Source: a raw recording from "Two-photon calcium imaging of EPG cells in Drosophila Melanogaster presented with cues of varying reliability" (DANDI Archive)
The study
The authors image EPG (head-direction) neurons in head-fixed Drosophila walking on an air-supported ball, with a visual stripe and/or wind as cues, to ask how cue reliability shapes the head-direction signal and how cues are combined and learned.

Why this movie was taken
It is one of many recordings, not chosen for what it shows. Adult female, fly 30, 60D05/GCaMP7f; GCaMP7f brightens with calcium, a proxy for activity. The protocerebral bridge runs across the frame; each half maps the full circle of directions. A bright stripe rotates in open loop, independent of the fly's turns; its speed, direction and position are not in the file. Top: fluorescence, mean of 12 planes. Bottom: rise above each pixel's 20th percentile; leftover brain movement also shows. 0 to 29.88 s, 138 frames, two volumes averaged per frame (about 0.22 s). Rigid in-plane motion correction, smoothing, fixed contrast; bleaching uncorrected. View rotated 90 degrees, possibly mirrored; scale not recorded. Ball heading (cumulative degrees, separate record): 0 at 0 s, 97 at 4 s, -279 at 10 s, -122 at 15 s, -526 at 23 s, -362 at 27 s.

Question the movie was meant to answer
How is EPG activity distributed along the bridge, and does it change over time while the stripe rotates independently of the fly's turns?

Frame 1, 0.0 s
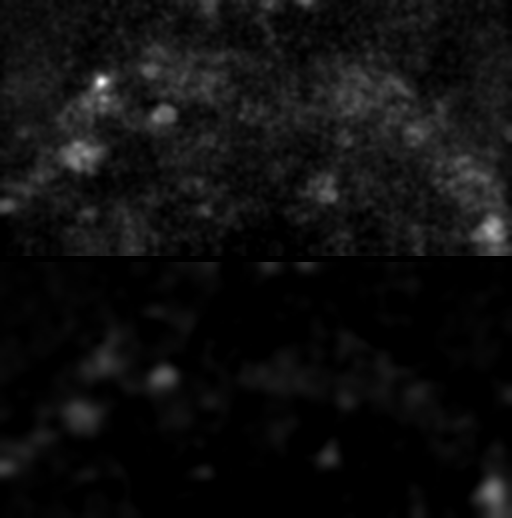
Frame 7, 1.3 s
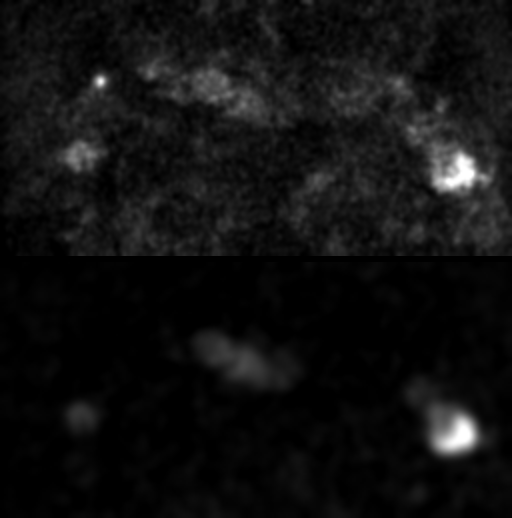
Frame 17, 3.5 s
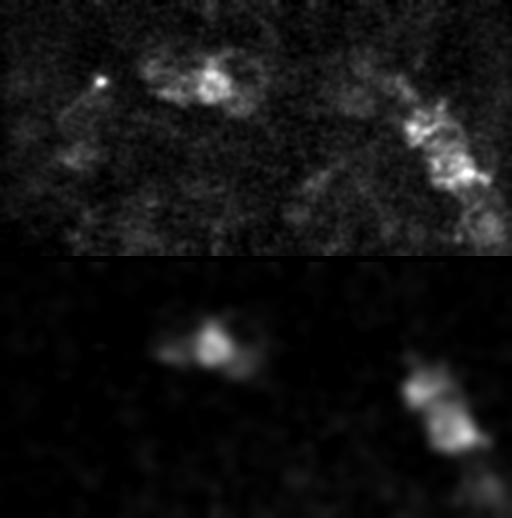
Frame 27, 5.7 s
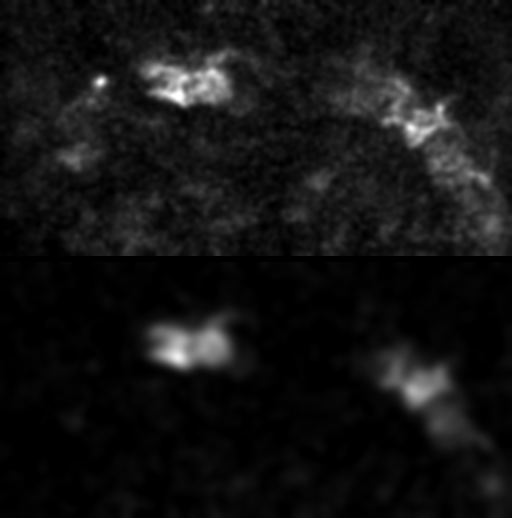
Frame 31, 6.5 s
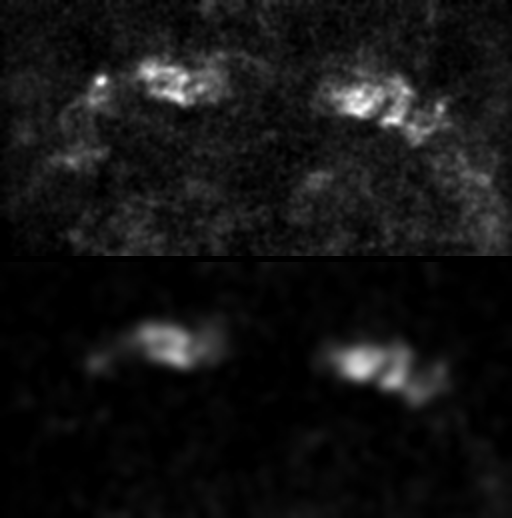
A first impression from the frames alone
The fly's turn direction appears to depend on bump position, switching sign at about the same two ring positions each lap. Frames plus ball record: the net ball turn is positive from 0 to 4 s, negative to 10 s, positive to 15 s, negative to 23 s and positive to 27 s. Positive-to-negative switches fall near 4 s and 15 to 16 s, when activity passes from the outer region of the brighter half to its medial neighbour. Negative-to-positive switches fall near 10 s and 23 s, when the bump is at the outer end of the partner half. The notes used the ball only as a possible cause of bump movement. The reverse reading fits too. Positive turns are the sign that moved this fly's bump forward in closed loop, so the fly turns forward when the bump is behind one position and backward once it is past it. That is what steering toward a goal heading would produce. From other work, central-complex output neurons compare the EPG heading with a goal to steer. A direct reflex toward the stripe would look the same, and the pattern would also explain the similar net ball turn of about 240 degrees per lap. Only about two cycles are available, with sparse heading samples, so coincidence is possible.

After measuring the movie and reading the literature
Fly's turning is locked to compass bump position
In both recordings of one fly made while a bright stripe circled it, the fly turned one way when its brain compass signal was in one part of the ring and the other way in the opposite part, but two other flies did not clearly do this and we cannot tell whether the compass or the stripe itself drove the turns.

Not tested: whether the compass causes the turns; no perturbation or stripe trace exists. Tested and failed: the same fly in closed loop does not turn by the same rule (R2 0.02; sign agreement 36-41%).

What is seen is narrower. As a stripe circled this fly, its EPG bump swept the bridge at 31 deg/s, and its turning changed sign at about the same two bump positions each lap: phases -94 and -70 deg one way, 81 and 45 deg the other. Ball velocity follows one cosine of bump phase (R2 0.78, P = 0.012), with similar phase in each of the two laps. Bump speed is the same for both turn signs, so turning is not moving the bump.

In the same fly's other open-loop movie the bump goes the opposite way at about 189 deg/s. Turning again follows bump phase (R2 0.77, P = 0.009), with preferred phase 1 deg away (95% -24 to +23). So it holds in 2 of 2 open-loop movies of this fly. It is not significant in 2 of 2 open-loop movies of other flies, nor in 2 of 2 closed-loop clips. The claim covers one fly.

Against the reading: heading is sampled at 1 s and the fast lap lasts 1.9 s; nearby frequencies fit almost as well and a mismatched bump gives R2 0.34. Unrefitted slow-to-fast prediction has R2 0.30, and shifted predictions reach r = 0.85, although no surrogate pair matches the true one (0 of 5000). The phase match alone could arise about one time in eight. The reader's net turn per lap is a steady bias, -244 to -279 deg per slow lap but about -20 per fast lap.

Could processing have made this? The ball record is independent of the images, so the 12-plane mean, the two-volume averaging and rigid correction cannot create a link to turning; they could only blur phase. No repeated frames were found. One-second heading sampling could distort the fast result, not the slow one. The 30-s excerpts give few slow cycles.

Cause is inferred. The open-loop sign would make the crossing near -90 to -110 deg stable, and the closed-loop bump averaged -92 deg, but with 21% of frames more than 90 deg from it. A constant-speed stripe predicts turning as well as the bump, so I favour a direct response to the stripe, without proof.

The nearest paper opened describes sinusoidal steering around a goal in closed loop (PMC10881397); compensatory turns after bump displacement are also known. What is left is one fly showing that shape under continuous open-loop rotation in both directions. The source-paper passages read do not analyse this.

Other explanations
1. Direct turn toward the stripe versus goal steering from the bump: not separable. The missing closed-loop rule counts against a goal that is always used, and also against a reflex that is always active; walking state or a changed offset could explain either. Reflex about 60%, EPG/goal about 20%.

2. Following stripe motion (optomotor). Against: net turning is negative for both bump directions, and the sign reverses within laps at constant bump speed. As main cause <5%.

3. Spontaneous alternation coinciding with the lap. Against: the rhythm changes with the lap, about sixfold, in 2 of 2 movies. For: only about two slow cycles. About 7%.

4. Ball turns drive the bump. Against: same bump speed for both turn signs. <3%.

5. Stripe light disturbing ball tracking. Against: other flies show near-zero ball velocity in still stretches under the same kind of stimulus (rec_15982046 3-8 s, rec_15982103 0-6 s). About 3%.

6. Sampling alias in the fast movie. The ball record cannot tell 0.47 from 0.53 Hz (both R2 0.80). Any phasor from 0.46 to 0.54 Hz except 0.50 fits at R2 0.62 to 0.80, and a mismatched movie's bump gives R2 0.34 because its stripe speed is similar. So the fast movie supports locking near the lap frequency, with modest precision. About 5% that an unrelated near-2-s alternation is the source.

7. Projection, averaging, excerpting: see full report; unlikely.

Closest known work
Nearest: PMC10881397 (opened in passages). Walking flies in closed loop; describes and models rotational velocity varying sinusoidally with heading minus goal, with stable goal and unstable anti-goal. Same: one-cycle sinusoid with two zero crossings. Differs: closed loop with inferred goals. Left as new: the same shape in one fly during continuous open-loop rotation in two directions, with the cause untested.

PMC10881393 (opened in passages): PFL3 compares EPG heading with goal; corrective turns after 90-deg bar jumps with a 2-s open-loop hold. Same logic; not continuous rotation.

PMC12279373 (opened in passages): displacing the EPG bump triggers compensatory turns; supplies the causal step missing here.

PMC6856357 (opened in passages): flying flies under a slowly rotating polariser in open loop keep chosen headings. Closest stimulus; flight, no imaging.

PMC10115446, PMC3922833 (abstracts only): bar and figure tracking in flight. PMC12714015 (abstract only): goal kept over days.

From memory only, not read: open-loop bar-position torque curves (Reichardt and Poggio), Green et al. 2019; leads for the reflex reading.

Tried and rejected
Bump versus ideal stripe: no difference.

Closed-loop rule: absent in 2 of 2 clips. Turning is small there (SD 10.7 deg/s against 52.5 in the main movie), so weak steering may be missed, but open-loop-sized steering (predicted SD 42 to 48 deg/s) is ruled out for that clip if the offset was the same.

Lag: the phases imply a lag of 0 +/- 0.11 s relative to the calcium bump if the offset is shared. Yet in the main movie the fit is slightly better with the bump taken 0.5 to 1 s earlier (R2 0.82 against 0.78), so no lag is claimed.

Other fly rec_15982046: R2 0.49 in its walking stretch, chosen after seeing the data and without a null; not counted.

Per-lap net turn: rejected.

Mismatched bump and ball: up to R2 0.34 for the fast movie, the level shared stripe speed alone can give.

PCA and Fourier phase accumulate different lap counts in the fast movie, so only phase modulo one turn was used. Permutation P values were set aside because velocity is autocorrelated.

